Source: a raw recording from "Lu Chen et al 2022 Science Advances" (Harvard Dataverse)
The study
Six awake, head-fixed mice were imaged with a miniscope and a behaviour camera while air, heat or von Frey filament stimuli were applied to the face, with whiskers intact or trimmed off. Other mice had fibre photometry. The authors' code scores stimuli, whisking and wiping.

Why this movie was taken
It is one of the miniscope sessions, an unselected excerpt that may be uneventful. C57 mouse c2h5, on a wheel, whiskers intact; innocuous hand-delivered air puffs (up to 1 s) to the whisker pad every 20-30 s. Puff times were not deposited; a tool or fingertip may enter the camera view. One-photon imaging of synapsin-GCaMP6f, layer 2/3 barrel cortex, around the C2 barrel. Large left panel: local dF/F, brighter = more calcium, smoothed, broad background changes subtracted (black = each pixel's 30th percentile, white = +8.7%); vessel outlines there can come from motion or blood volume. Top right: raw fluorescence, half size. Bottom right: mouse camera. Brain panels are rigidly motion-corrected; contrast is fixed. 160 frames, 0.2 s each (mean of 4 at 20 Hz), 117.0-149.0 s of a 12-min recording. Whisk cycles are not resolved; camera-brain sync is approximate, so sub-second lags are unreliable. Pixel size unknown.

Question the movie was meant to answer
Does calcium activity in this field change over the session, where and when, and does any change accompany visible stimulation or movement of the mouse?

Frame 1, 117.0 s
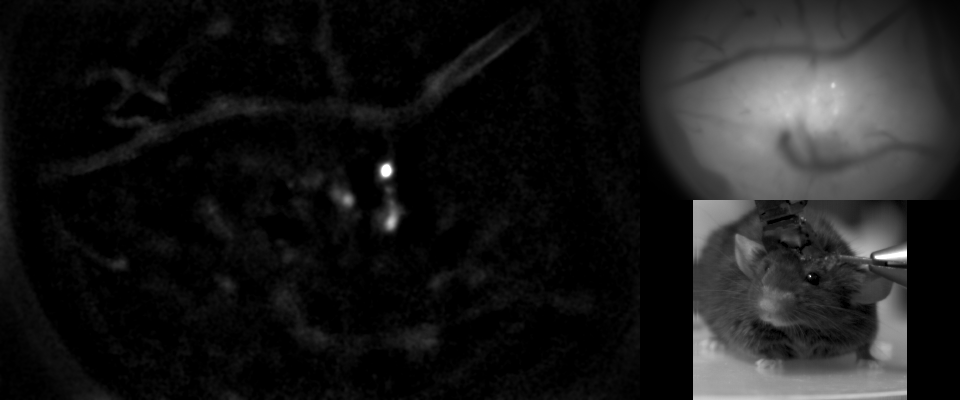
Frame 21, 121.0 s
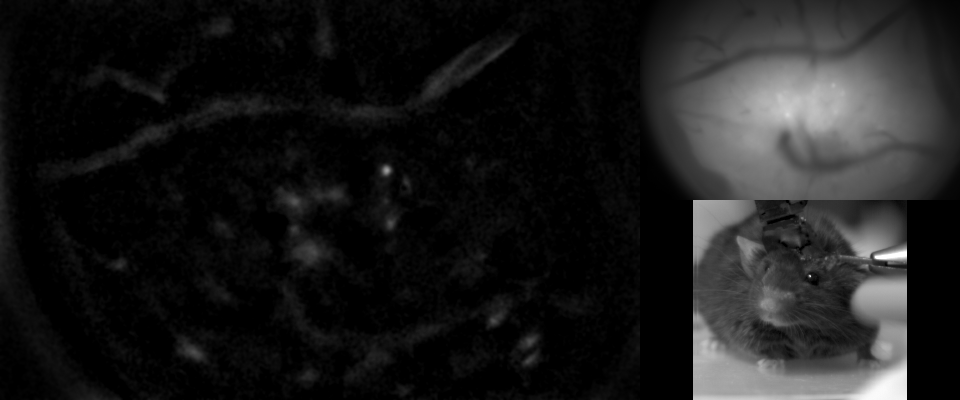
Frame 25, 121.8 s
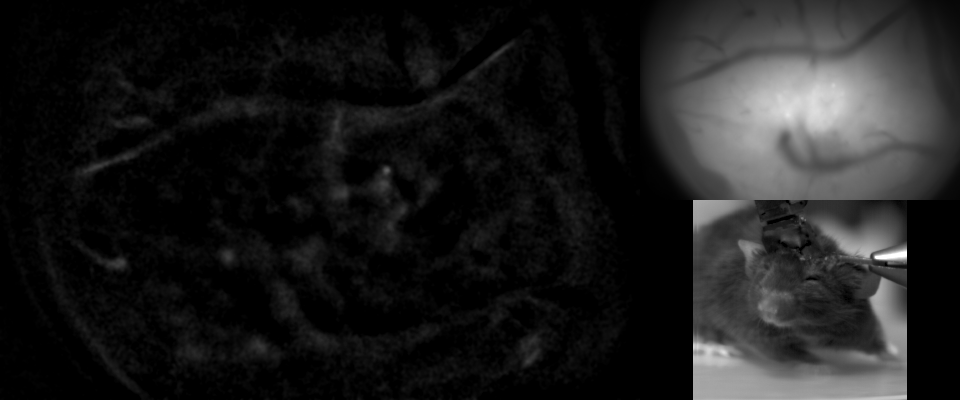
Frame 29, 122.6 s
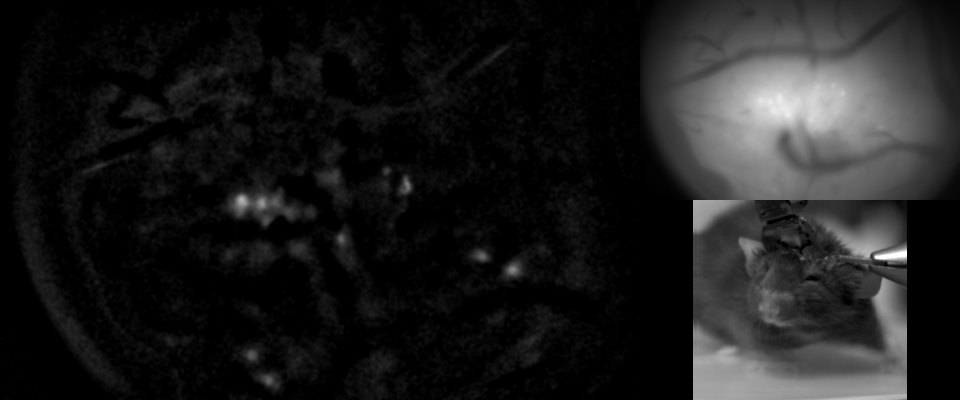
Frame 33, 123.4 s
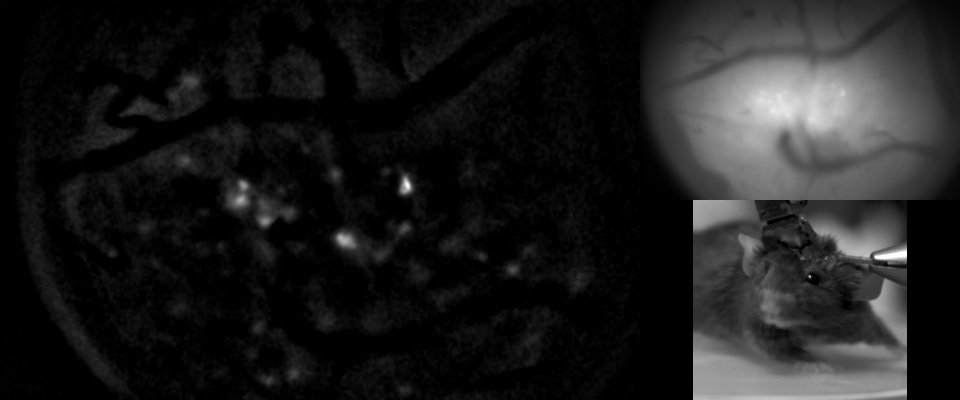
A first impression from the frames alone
Adjacent neurons appear to divide behavioural state: one bright at rest, its neighbour bright in and just after running. Frames: the first neuron is bright while the mouse sits still (117-119 s, 131.5-135 s) and dark or faint through most stepping. Its neighbour is dark in those rest periods and bright during or just after movement (123.0-123.6, 128.5-129.7, 137.3-139.3 s). A third cell between them and the large vessel is visible at both 129.7 and 131.5 s in the same place while brightness passes from one neighbour to the other, so they are probably two cells and not one cell displaced by motion. Established: some layer 2/3 neurons are suppressed and others enhanced by locomotion or whisking. Inference: a local push-pull pair. Caveat: vessel contrast also differs between rest and running, so a different focal depth in each state could reveal a different cell.

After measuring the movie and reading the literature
Two nearby neurons, rest-run division not shown
Two nearby cells in the mouse whisker cortex flash at different times, but the idea that one marks rest and its neighbour running is not borne out: each fires at least once in the other state, one stays silent through a whole rest, and this short clip has too few flashes to prove even a weak preference.

Not testable here: state tuning across many running bouts, the link between the cells, and a focus-free view. The clip holds three stepping bouts and ten onsets, and simulated state-tuned cells with so few events are often missed (27-37% detected with 4 events, all in the preferred state).

What is seen: two spots about 24 display pixels apart take turns being bright. They are 2 of 2 real sources: fixed in place, with exponential decays, and bright together at 138.5 s.

The claim was that one cell marks rest and its neighbour running and its aftermath. Cell A's brightness in the first rest is the tail of an event before the clip. It has three new onsets: two at rest, one of these as movement starts, and one in running; it is silent throughout the rest at 142.0-145.8 s. Cell B has seven, six with movement and one at 144.0 s in that same rest. That is about 2 s after stepping stopped, so a generous 'just after running' could absorb it, but with that window neither cell differs from chance (B p=0.128, A p=0.26). An exclusive division therefore fails on counts. A mild preference, mainly in B, remains possible: 72% of its rises fall in stepping against 53% of the time (p=0.057), p=0.014 under a looser movement definition.

The opposition between the cells is weak. The correlation is -0.40, but -0.16 without the first 9 s, and with a wider background subtraction +0.02: excerpting and processing produced much of it. Events and frame-to-frame changes are not significantly opposed (-0.16, p=0.21; -0.06). After frame 112 A has no events, so that stretch says nothing about coupling. Removing vessel sharpness halves the correlation to -0.20, which meets the proposer's refutation test, although waveforms argue against focus as the main cause. Averaging to 0.2 s cannot create alternation lasting seconds.

Opposite-state neighbours are mildly in excess in this movie (14 of 39, 8.6 expected, p=0.015), less so with other cut-offs, and in 0 of 3 other movies with enough cells.

Inferred: two sparse, largely unrelated neurons, B perhaps favoured by movement. Mixed running modulation in L2/3 barrel cortex is already reported (PMC6565743), so nothing new is shown. The source paper was not found; only the dataset record was read.

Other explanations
1. Mild state preference of one or both cells, without local interaction (about 30%). For: B 6 of 7 onsets with movement, A 2 of 3 at rest; leaning p values above. Against: B at 144.0 s rest (unless 2 s later counts as 'just after running'; with stepping plus 2.4 s B gives p=0.128 and A p=0.26), A at 138.5 s running, A silent in the last rest. Underpowered, so not excluded.
2. Focus or blood-volume change as main cause (about 7%). For: sharpness index correlates -0.47 with A and +0.54 with B; A-B falls from -0.40 to -0.20 with sharpness, -0.30 with brightness, -0.08 with both removed, the reader's own refutation criterion. Against: waveforms are fast rises with exponential decay; sharpness correlates only 0.17 with running. Frames of matched sharpness (22 stepping, 44 still): A still differs, 11.9 / 18.8, but this includes the pre-clip decay; B 12.3 / 14.2. Two-photon imaging could not be done.
3. Push-pull circuit between the two cells (about 2%). For: the impression of alternation only. Against: co-active at 138.5 s; B peaks at 129.5 s and is decaying about 1.4 s before A rises at 130.9 s; no event-level anticorrelation. Connectivity untested.
4. One cell displaced by motion (<1%): excluded by frame 108 and fixed centroids.

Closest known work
Nearest, opened in passages: PMC6565743, two-photon imaging of barrel cortex L2/3 and L5; running with whisking raises activity in most neurons and lowers it in some (Fig. 2e, 342 L2/3 cells). Same: area, layer, rest versus running, both signs. Differs: many bouts, many cells; searching it for spatial terms returned no neighbour opposition. Left as new: nothing demonstrated; only the untested idea of opposed neighbours.
PMC10263341 (opened): membrane potential in barrel cortex, quiet versus whisking; intracellular, no neighbour pairs.
PMC4451462 (opened): enhanced and suppressed L5B motor cortex neurons in movement; other area and layer.
PMC13331482 (opened): unlike functional subpopulations intermingled salt-and-pepper in mouse sensorimotor L2/3; reach task.
PMC9633707 (abstract only): salt-and-pepper whisker tuning in S1 L2/3.

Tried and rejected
Displayed dF/F traces clip at black; raw panel used instead. My earlier use of the A-B correlation of +0.53 after frame 112 as a reversal is withdrawn: A has no rise there (sum 0), so it is shared slow change; the same window's frame-to-frame correlation is 0.10. The circular-shift p=0 for A-B was set aside because 29 of 253 pairs pass a like test. Regression on sharpness, brightness and shift together (-0.01) was too flexible; simpler versions are quoted. A check stopped at a one-ROI movie and was repeated. Motion energy is contaminated by the hand or tool near 120.6-121.4 and 140.7-141.6 s. Whisking is unresolved; face-region motion was low but rising at 143.6-145.4 s (mean 1.20 then 1.76 against 0.86 at 117-119 s), so a small facial movement at B's rest event is possible. CNMF-E and the full 12 min were not available.

